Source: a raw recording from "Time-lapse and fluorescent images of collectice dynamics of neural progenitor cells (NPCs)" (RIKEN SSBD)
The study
The authors grow dissociated neural progenitor cells from E14 ICR mouse embryos on laminin-coated glass in DMEM/F12 with N2, bFGF and EGF. They examine how these elongated cells align and move in dense culture, around topological defects in their alignment, and in a thin lane. The cultures are not neuroepithelium.

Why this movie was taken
It follows a dense two-dimensional culture in a field chosen by the authors around a pair of defects, points where the cells' alignment direction is undefined (+1/2: comet-shaped pattern; -1/2: three-armed pattern). In the first frame the -1/2 defect lies just left of centre and the +1/2 defect about 190 µm to its right; these positions were inferred from measured cell orientation and are not labelled. Single panel, widefield phase contrast (grey), no fluorescent marker. Field 589 µm square, 0.92 µm per pixel; 192 frames, 5 min apart, 0 to 15 h 55 min after imaging began. No drug or stimulus is recorded. Contrast is fixed (gamma 0.8); whole-field brightening in the first hours is in the raw data and may be optical. Without a nuclear marker, single cells may be hard to follow where they are crowded.

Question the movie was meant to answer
How do the cells, their alignment and their local density behave over time around a +1/2 and a -1/2 defect, and do the two sites differ?

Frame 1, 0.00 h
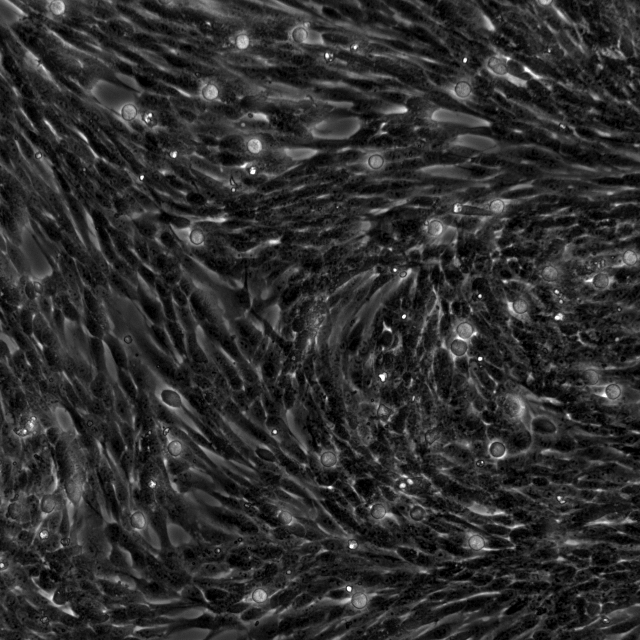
These are mouse neural progenitor cells, kept proliferative by bFGF and EGF and gripping a laminin-coated surface. Each cell is a slender spindle that crawls along its long axis. In dense cultures, such cells are known to glide past each other in both directions, and crowding and contact turn neighbours parallel. The sheet therefore has an axis of alignment but no shared heading, like a nematic liquid crystal. Where domains cannot be reconciled, defects remain, and the movie tests whether traffic there gathers or disperses cells.

The culture is already nearly confluent and ordered. Cells above the centre lie nearly side to side, while those on the left run steeply downward; near the -1/2 site these domains and the arc to its right meet around thinly covered ground with flat, spread processes. To the right, cells bend around the +1/2 site, its rounded head facing the -1/2 defect and its tail opening away. Inside that bend, many profiles are short and polygonal, suggesting crowded or tilted cells, though one frame cannot show accumulation. Smooth, pale patches between spindles are probably gaps or very flat cells. Scattered round cells, including a touching pair inside the bend, may be in or just past mitosis, or poorly attached.

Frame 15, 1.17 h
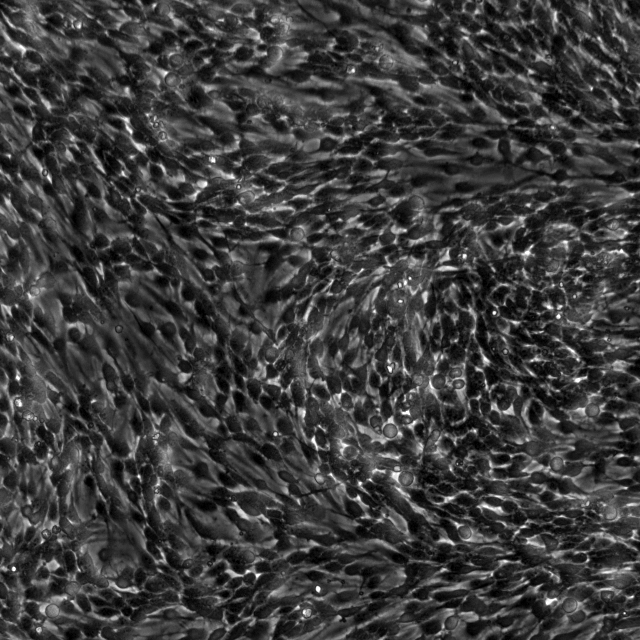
Cells across the whole sheet shorten, and many cells already in mitosis divide almost together. Between about 0.1 and 0.4 h, at least fifteen of the initial round cells, spread over every domain, cleave into touching pairs; some first show the bar of a metaphase plate. Both members of the pair inside the bend cleave, so they were probably two neighbouring mitotic cells. Over the same minutes, long smooth spindles give way to compact, dark teardrop and polygonal bodies with bright edges and paler, flat ground between them. By 1 h their typical extent along the local axis has fallen by about a fifth, with little change in width.

Crawling or proliferation could not reshape the sheet this fast; actomyosin contraction probably draws cytoplasm toward the nucleus. So many near-simultaneous divisions suggest release from a shared mitotic delay, perhaps during recovery from handling, a temperature change or an osmotic change, though none is recorded. In other mammalian cells, metaphases held in hypertonic medium pass out of mitosis synchronously [PMC2009059]. A focus shift could exaggerate the shortening but not the cleavage. The divisions are too few to explain the extra visible profiles, and neither change is specific to a defect.

The alignment pattern survives: cells still curve around the +1/2 site, while flat processes fan out at the -1/2 site. New round cells inside the bend by 1 h are consistent with continuing division.

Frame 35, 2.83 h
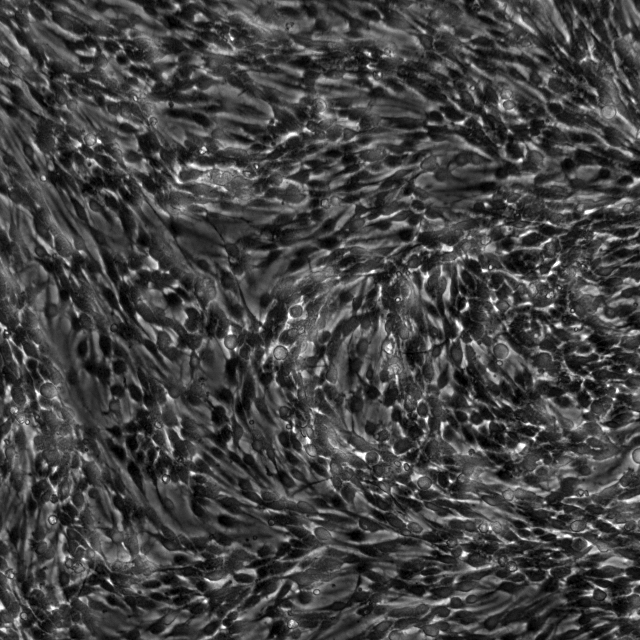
The cells partly regain their spindle shape and keep exchanging neighbours while the overall alignment holds, so the earlier shortening looks at least partly reversible. Long, parallel bodies and processes are again clear on the left. Within the bend, many of the compact polygonal profiles give way by 2.0 to 2.6 h to tapered cells fanning down and outward from its upper edge. Relaxed contractility and renewed adhesion to laminin probably let the cells extend, with neighbours guiding their axes, though focus may add to the change.

The two sites still differ. Flat, sparsely covered ground with thin processes persists at the -1/2 site, whereas bodies remain closely packed within the +1/2 bend. This is a lasting contrast, not yet evidence of net accumulation, because single cells cannot be followed through the crowd. Round cells come and go in both places; a touching pair inside the bend at 2.58 h is consistent with division.

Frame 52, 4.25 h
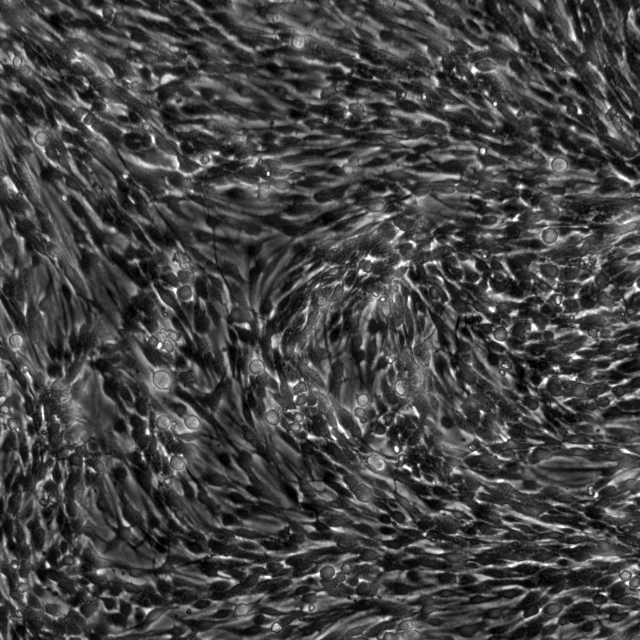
The cells continue to recover their elongated form, and local alignment sharpens as they do. Above the centre and along the lower edge, bodies taper into longer, parallel spindles. Within the +1/2 bend, the polygonal patch shrinks as cells form a more continuous fan, curving from its upper edge down and outward by about 3.5 to 3.75 h. Adhesion and protrusion probably stretch each cell while contact steers it along its neighbours; some compact cells remain toward the tail.

At the -1/2 site, flat cells or processes now span a clearer three-armed junction, with slender cells of the bend curving along one side. It stays thinly covered while the bend remains crowded, but longer cells alter the apparent packing, so accumulation is still unproven.

A touching round pair inside the bend at 3.33 h is consistent with division. Several round cells now lie left of and below the -1/2 site, so rounding is not confined to the crowded bend; mitosis and loosened adhesion both remain possible.

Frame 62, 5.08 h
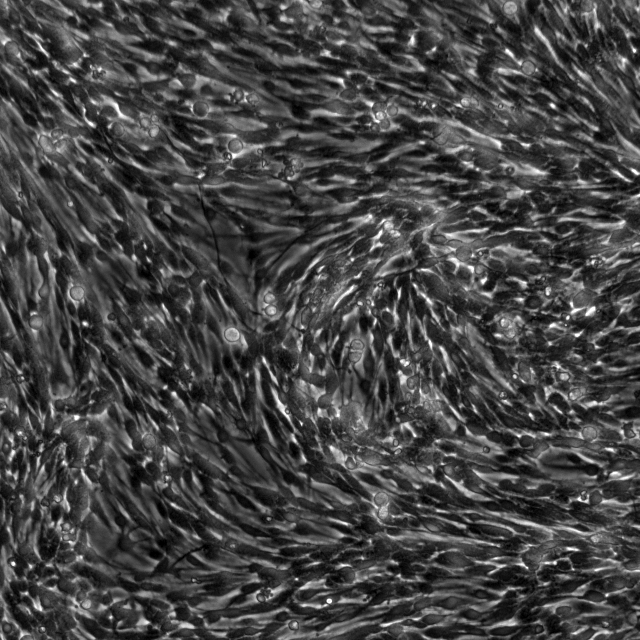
The cells inside the +1/2 bend now resolve into a single fan, with slender spindles converging on a point just beneath its upper edge by 4.8 to 5.1 h and splaying toward the tail. Continued elongation and contact alignment probably produce this, as polygonal profiles on the tail side give way to longer, more parallel cells, though some compact ones remain. Little flat ground is visible where the fan converges. That fits crowding near the core, but no net inflow can be followed, and the elongation alone changes apparent packing.

At the -1/2 site, flat ground crossed by long, thin processes remains open as a clearer triangle, so few cell bodies have settled there.

Most of the round cells left of and below this site are gone within the hour, which favours brief mitotic rounding over lasting poor adhesion, though detachment is possible. At its lower corner, a round cell at 4.92 h is replaced by a touching pair at 5.08 h, consistent with division.

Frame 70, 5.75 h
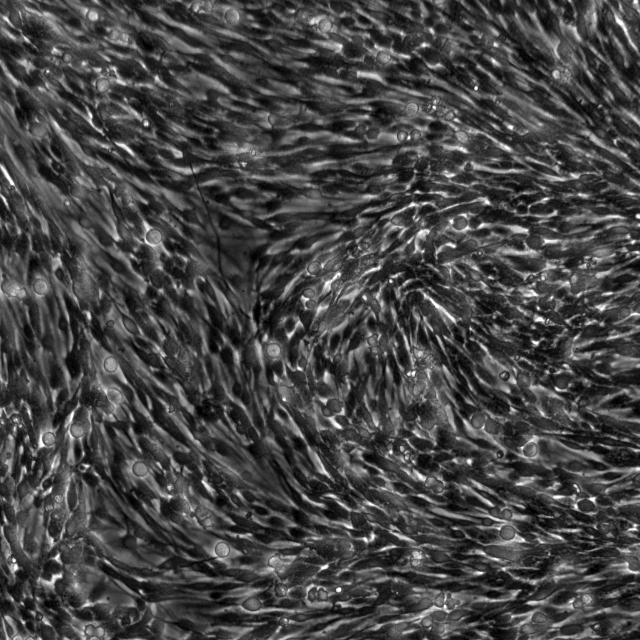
The cells at the +1/2 core now wrap around it more tightly. Spindles that met at a point beneath the upper edge of the bend increasingly arc over that point and turn into the tail, forming a small hairpin by 5.7 h. Contact guidance probably bends cells around the core while each slides along its own axis. The core stays within roughly a cell length of its earlier position.

Above and to the tail side of the core, compact, dark bodies appear among longer cells from about 5.3 to 5.4 h, and several persist. Local crowding or brief shortening could cause this; inflow is not shown.

At the -1/2 site the flat triangle shrinks, chiefly along its upper side, as spindle bodies occupy its margin. Sparse cover there is therefore not fixed, though the middle remains thin, still crossed by a long process.

The touching pair beside this site is gone, consistent with daughters respreading. New round cells are scattered mainly through the left and lower domains, so rounding still favours neither defect.

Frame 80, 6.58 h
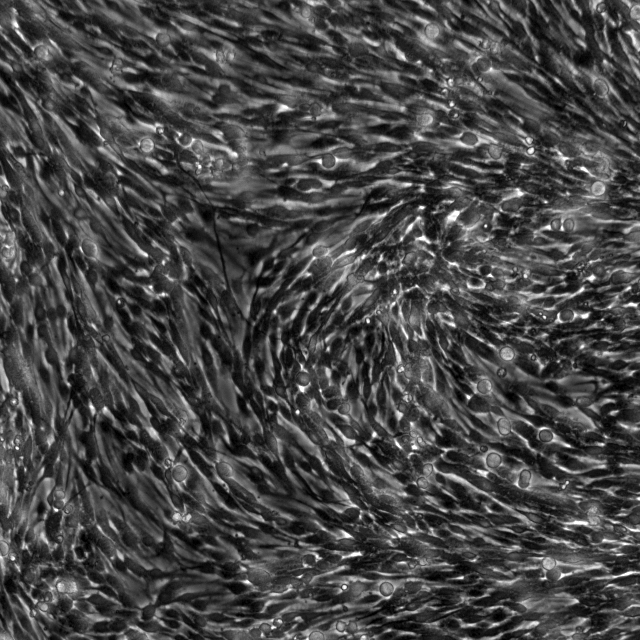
The +1/2 core loses its clean hairpin, as the spindles that turned tightly there give way to short, bright-edged bodies with mixed orientations by about 6.4 to 6.6 h. Such sharp bending probably leaves cells without a common direction to extend along; compression or tilting could also shorten them, so this is not proof of accumulation. Around this patch the bend holds, and cells on the side facing the -1/2 site form long, continuous arcs. The hairpin was therefore a passing arrangement of cells within a longer-lived pattern.

At the -1/2 site, flat ground remains open and crossed by thin processes, with no sustained filling beyond the earlier shrinkage.

Several round cells appear in the +1/2 tail by 6.58 h, one of them two-lobed, consistent with cytokinesis. Many rounded profiles here last only 10 to 20 minutes, short for a whole mitosis, so transient loosening or changing focus may contribute. This small cluster does not yet establish a difference in proliferation between the sites.

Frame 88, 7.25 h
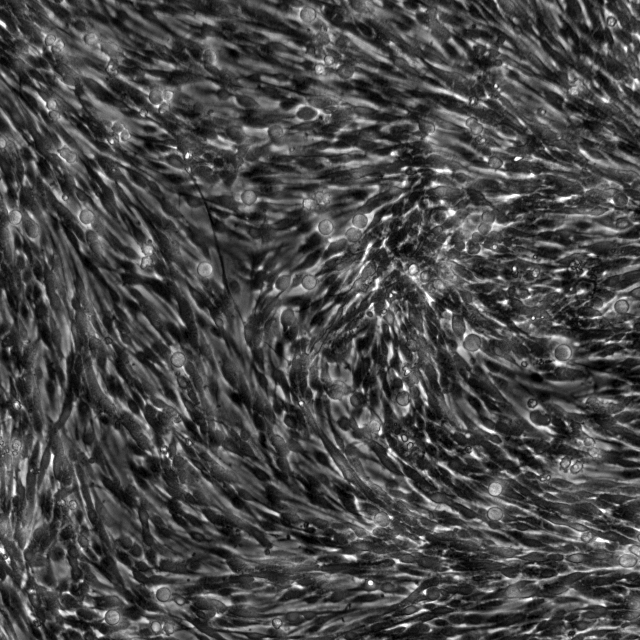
The +1/2 core reorganises again. Tapered cells below it line up into a tighter fan that meets in a narrow peak by 7.2 h, and the rounded arcs on the side facing the -1/2 site straighten into an oblique flank. Contact alignment probably restores order here as cells slide past one another. Just above the convergence, compact, bright-edged bodies remain tightly packed and reach further into the upper part of the bend, consistent with crowding or tilting, but not a measure of inflow.

In the +1/2 tail, the evidence for division is now stronger. One cell rounds up by 6.83 h and is a touching pair at 7.00 h; another, round by 6.92 h, becomes two-lobed by 7.17 h and a pair by 7.25 h. Short-lived rounding can therefore be mitotic, though not every round cell need be.

At the -1/2 site, flat ground narrows further but stays open. Round cells now also dot the bend's flank facing it, so they do not mark the +1/2 core specifically.

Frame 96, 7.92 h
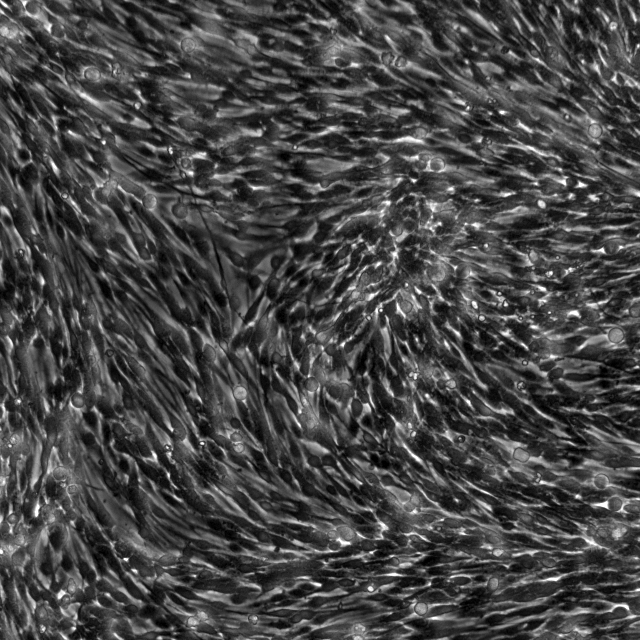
Cells in the +1/2 tail complete mitosis and rejoin the aligned sheet. Two neighbouring round cells on its lower side each become a touching pair by 7.33 h; the pairs flatten by 7.5 h and can no longer be told from the surrounding cells by about 7.6 h. This supports cytokinesis followed by quick readhesion to laminin, with neighbours probably guiding the daughters' spreading. The spindles still curve smoothly there, so division does not visibly disrupt the local alignment.

Most round cells on the flank facing the -1/2 site also disappear, which fits transient rounding, though their outcomes cannot be followed. Along this flank, bodies become shorter and more closely lined up obliquely by 7.8 to 7.9 h, while the narrow peak at the +1/2 core loosens. Compact bodies persist just above it, showing continued crowding rather than measured inflow.

At the -1/2 site, narrow spindles reach into the lower corner, but flat ground with thin processes remains open, so the earlier narrowing has not progressed to closure.

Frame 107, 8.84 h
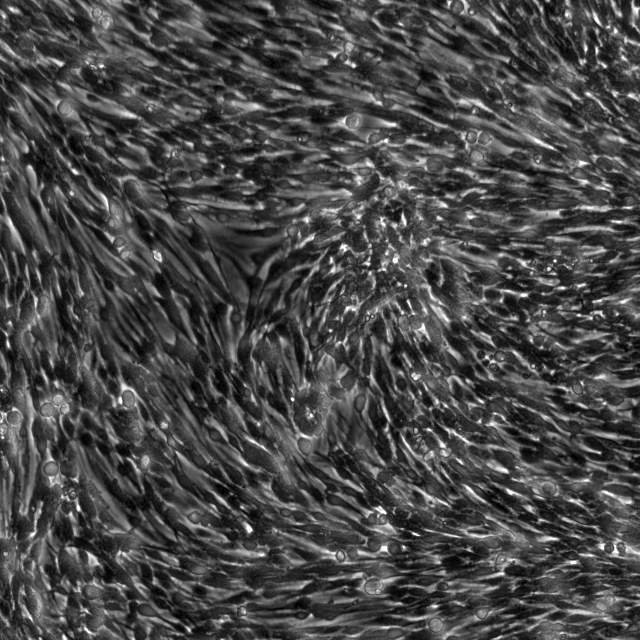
The +1/2 core loses local order again, and the defect begins to move head-first toward the -1/2 site. Until about 8.5 h the cells on that side form a coherent oblique flank, with a splayed fan beneath it. By 8.7 to 8.8 h much of the flank breaks into short, bright-edged bodies of mixed orientation. Crowding, tilting or contraction where directions conflict could cause this.

Measured alignment puts the two defects about 135 µm apart by 8.8 h, after hours near 155 µm, and the -1/2 defect has not moved. Cells around the +1/2 core drift the same way at roughly 10 µm/h while the lower domain drifts oppositely, so the motion belongs to the cells. In other work, these progenitors are described as extensile, with flow from a +1/2 defect's tail to its core that falls off at its head [PMC10019763]; this drift fits that.

At the -1/2 site, spindles still border flat ground spanned by branching processes, so the junction neither fills nor closes. Thin ground also opens below the bend, so sparse cover is not unique to this defect.

Above the +1/2 tail, round cells at 7.92 and 8.67 h are each replaced by a touching pair by 8.09 and 8.84 h, consistent with division. Another round cluster appears in the far-left domain, so rounding remains widespread.

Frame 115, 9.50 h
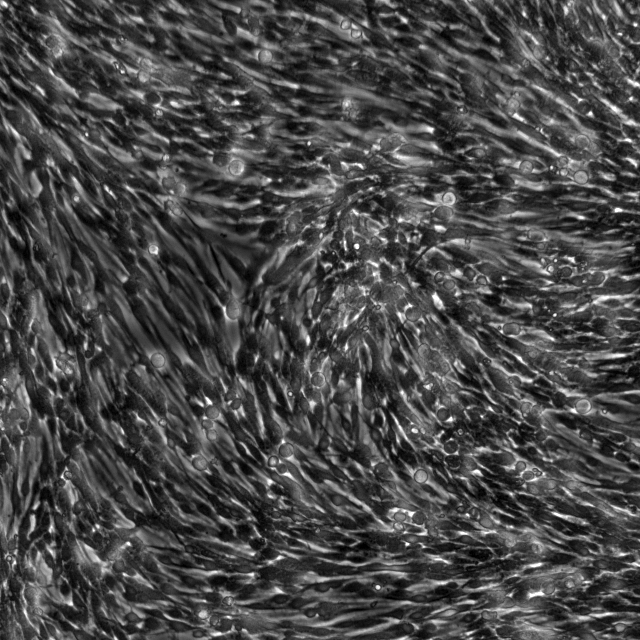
The +1/2 defect keeps moving head-first toward the -1/2 site, and its bend partly repairs its alignment while the core stays disordered. Measured alignment brings the two defects from about 135 to about 95 µm apart by 9.5 h, with nearly all the movement on the +1/2 side. Cells from its tail to its head drift that way at about 11 to 15 µm/h, slower than the defect itself, so neighbours must also be turning to rebuild the bend farther along.

On the flank facing the -1/2 site, mixed short bodies give way by 9.4 to 9.5 h to longer cells that arc over the core, probably through sliding and contact alignment. Inside, compact bodies persist, and on the tail side a dark process bends sharply from about 9.4 h, suggesting that cells still meet conflicting directions there.

Thin ground below the bend is largely covered by aligned spindles by 9.4 to 9.5 h. At the -1/2 site, bordering cells shrink the flat triangle, but it remains open. Sparse cover is thus more persistent at this defect, although sliding, spreading or division could have closed the other gap.

Just tail-side of the core, two neighbouring cells, round at 9.25 h, are each replaced by a touching pair by 9.50 h, consistent with division. Division can therefore add cells near the core, so crowding need not reflect inflow alone.

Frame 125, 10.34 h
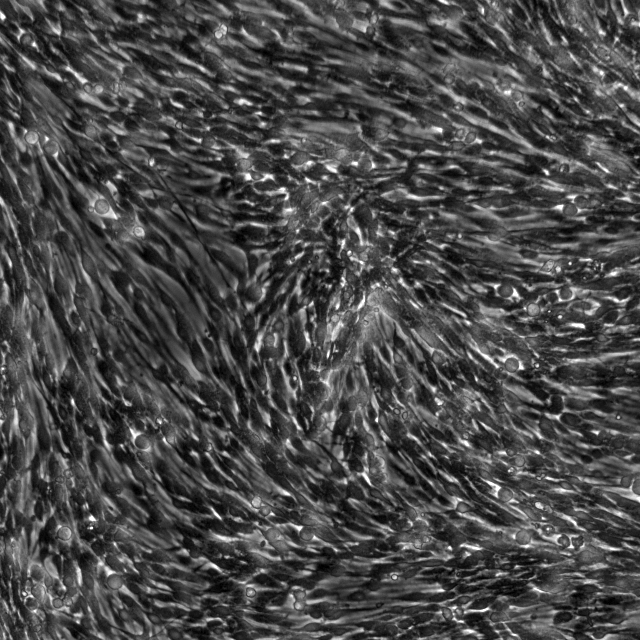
The +1/2 defect continues toward the -1/2 site as its cells regain a directed fan without uniform order. Measured alignment puts the defects only about 65 to 75 µm apart by 10.3 h, with the -1/2 defect still in place. Cells between and around them keep drifting toward the -1/2 side at roughly 10 to 15 µm/h. By about 10.1 to 10.3 h, cells on the two flanks of the bend meet along an irregular, bright-edged seam, with slender spindles splaying below it. Contact alignment probably restores order within each flank, while cells at the seam still lack a shared direction. The long arcs facing the -1/2 site break back into short bodies, so their repair was temporary. From about 9.9 h, thin dark processes cross the fan against its alignment, perhaps as cells overlap in layers where crowded.

At the -1/2 site, spindles encroach on the flat ground, especially from above, leaving a narrower patch with smooth cells and thin processes. The contrast between the sites is weakening as they approach each other.

In the lower fan, a cell round at 9.92 h is paired by 10.09 to 10.17 h, consistent with continued division. A rounded cluster near the convergence lasts from 9.75 to about 10.0 h, then turns granular; its fate is unclear.

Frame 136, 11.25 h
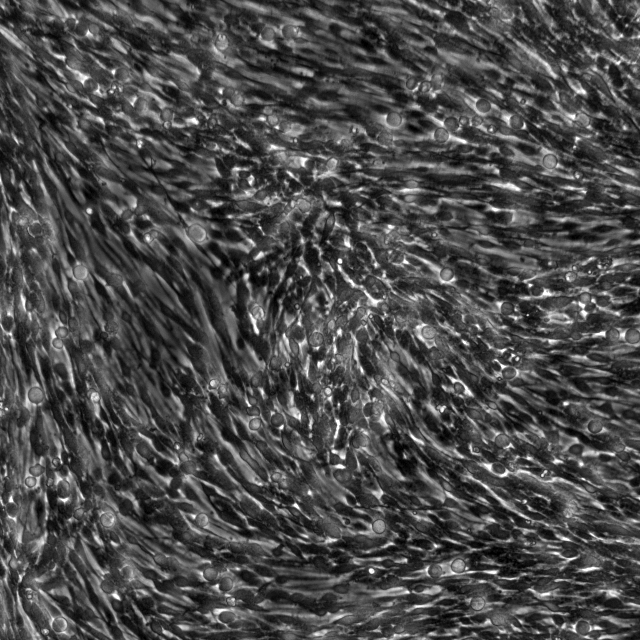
The +1/2 and -1/2 defects come together and begin to cancel. Measured alignment leaves them about 50 to 60 µm apart near 11.0 h; by 11.1 to 11.25 h the alignment of small groups of cells starts to run through continuously, with no separate pair, though some averages still resolve one. The -1/2 defect stays close to its original place until about 10.8 h, so the +1/2 side did most of the travelling. Cells around both sites still drift in that direction. Sliding and contact guidance probably let the domains that met at the -1/2 junction join with those bent around the +1/2 core.

Single cells are not yet orderly. The sharp seam between the flanks holds until about 10.7 h, then compact, bright-edged bodies spread down it into the tail by 11.1 h, probably because cells meeting there cannot extend along a shared axis. Nearer the upper edge of the bend, and closer to the -1/2 site, short bodies line up into a second, broader fan by 11.25 h.

At the -1/2 site, long parallel spindles now cross most of the formerly flat ground. Its sparse cover was thus long-lived but not permanent, and its loss coincides with the loss of the three-armed junction.

Round cells remain scattered across the sheet, favouring neither defect. Below the bend, one round at 10.92 h is two-lobed at 11.09 h, consistent with cytokinesis.

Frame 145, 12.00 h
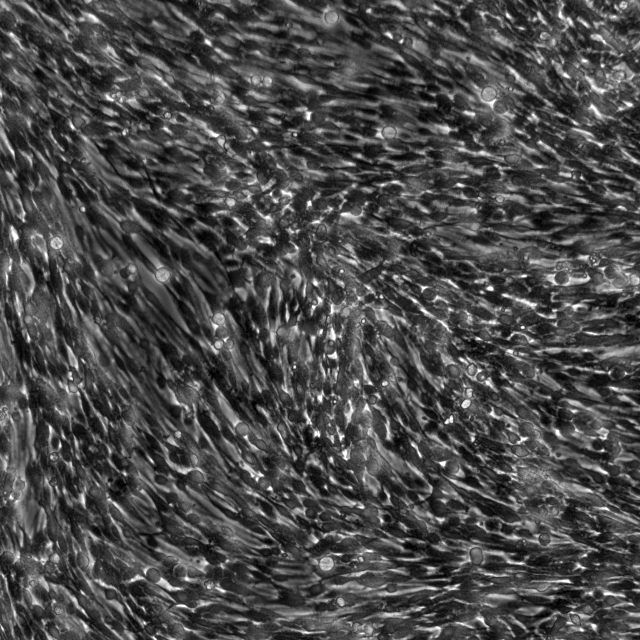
The two defects cancel. Between 11.5 and 11.9 h, measured alignment averaged over a few cells shows no defect in the central field; a close pair reappears only briefly near 12.0 h. Oppositely charged defects are expected to vanish together, and in other spindle-cell layers, such as myoblasts, mobile +1/2 defects are seen to annihilate with -1/2 defects [PMC10019763]. Joining their domains removes a conflict of direction that neither site could resolve alone.

Where the defects met, cells still change direction abruptly. The broad fan near the upper edge holds until about 11.3 h, then breaks into short, polygonal bodies by about 11.7 h. From 11.75 h, cells again converge farther toward the former tail, with a bright-edged seam and short parallel spindles below it. This is a sharp local splay within otherwise continuous alignment, not a lasting +1/2 defect; conflicting contact guidance and sliding probably keep remaking it.

At the former -1/2 site, aligned spindles remain across the gap and the flat triangle does not reopen, though pale strips persist between them. Beside the splay, one large round cell, present by 11.67 h, is replaced by a touching pair by 12.00 h, with another pair just below, consistent with division. Round cells become fewer in the upper domain.

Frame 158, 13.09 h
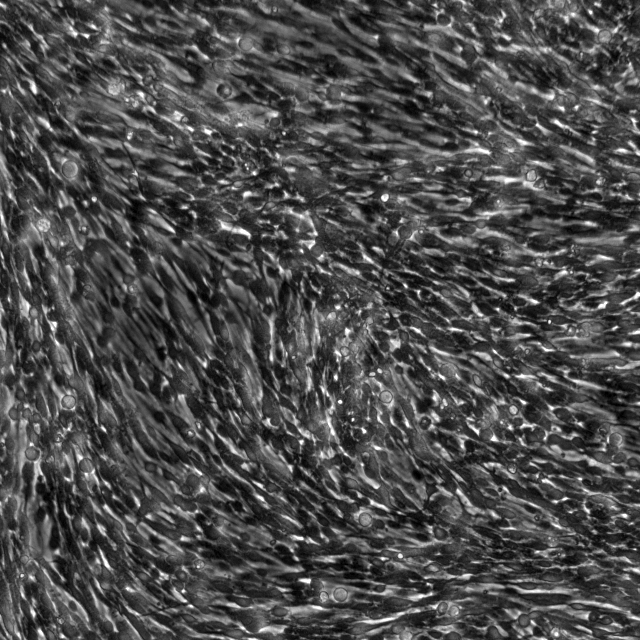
The cells are smoothing what remains of the cancelled defect pair. The seam and narrow convergence fade by about 12.5 to 12.75 h, leaving steep, parallel spindles that end abruptly beneath a band of compact, mixed-orientation bodies. Contact alignment probably orders each side, while cells at this boundary still have no common axis to extend along.

Cells on both sides of the column now slope in nearly the same direction, with little arching over its left side, as expected once the bend and the three-armed junction have merged. Measured over groups of cells, alignment passes through the region without a defect; only at nearly single-cell scale do small opposite pairs still flicker at the edge of the column. At the former -1/2 site, aligned spindles keep the gap covered, so its sparse cover has not returned.

Division continues away from the column. In the upper domain, a round cell at 12.00 h is a touching pair by 12.17 h and another, round at 12.34 h, is paired by 12.50 h. Both pairs soon become indistinguishable from the surrounding aligned spindles, consistent with cytokinesis and respreading.

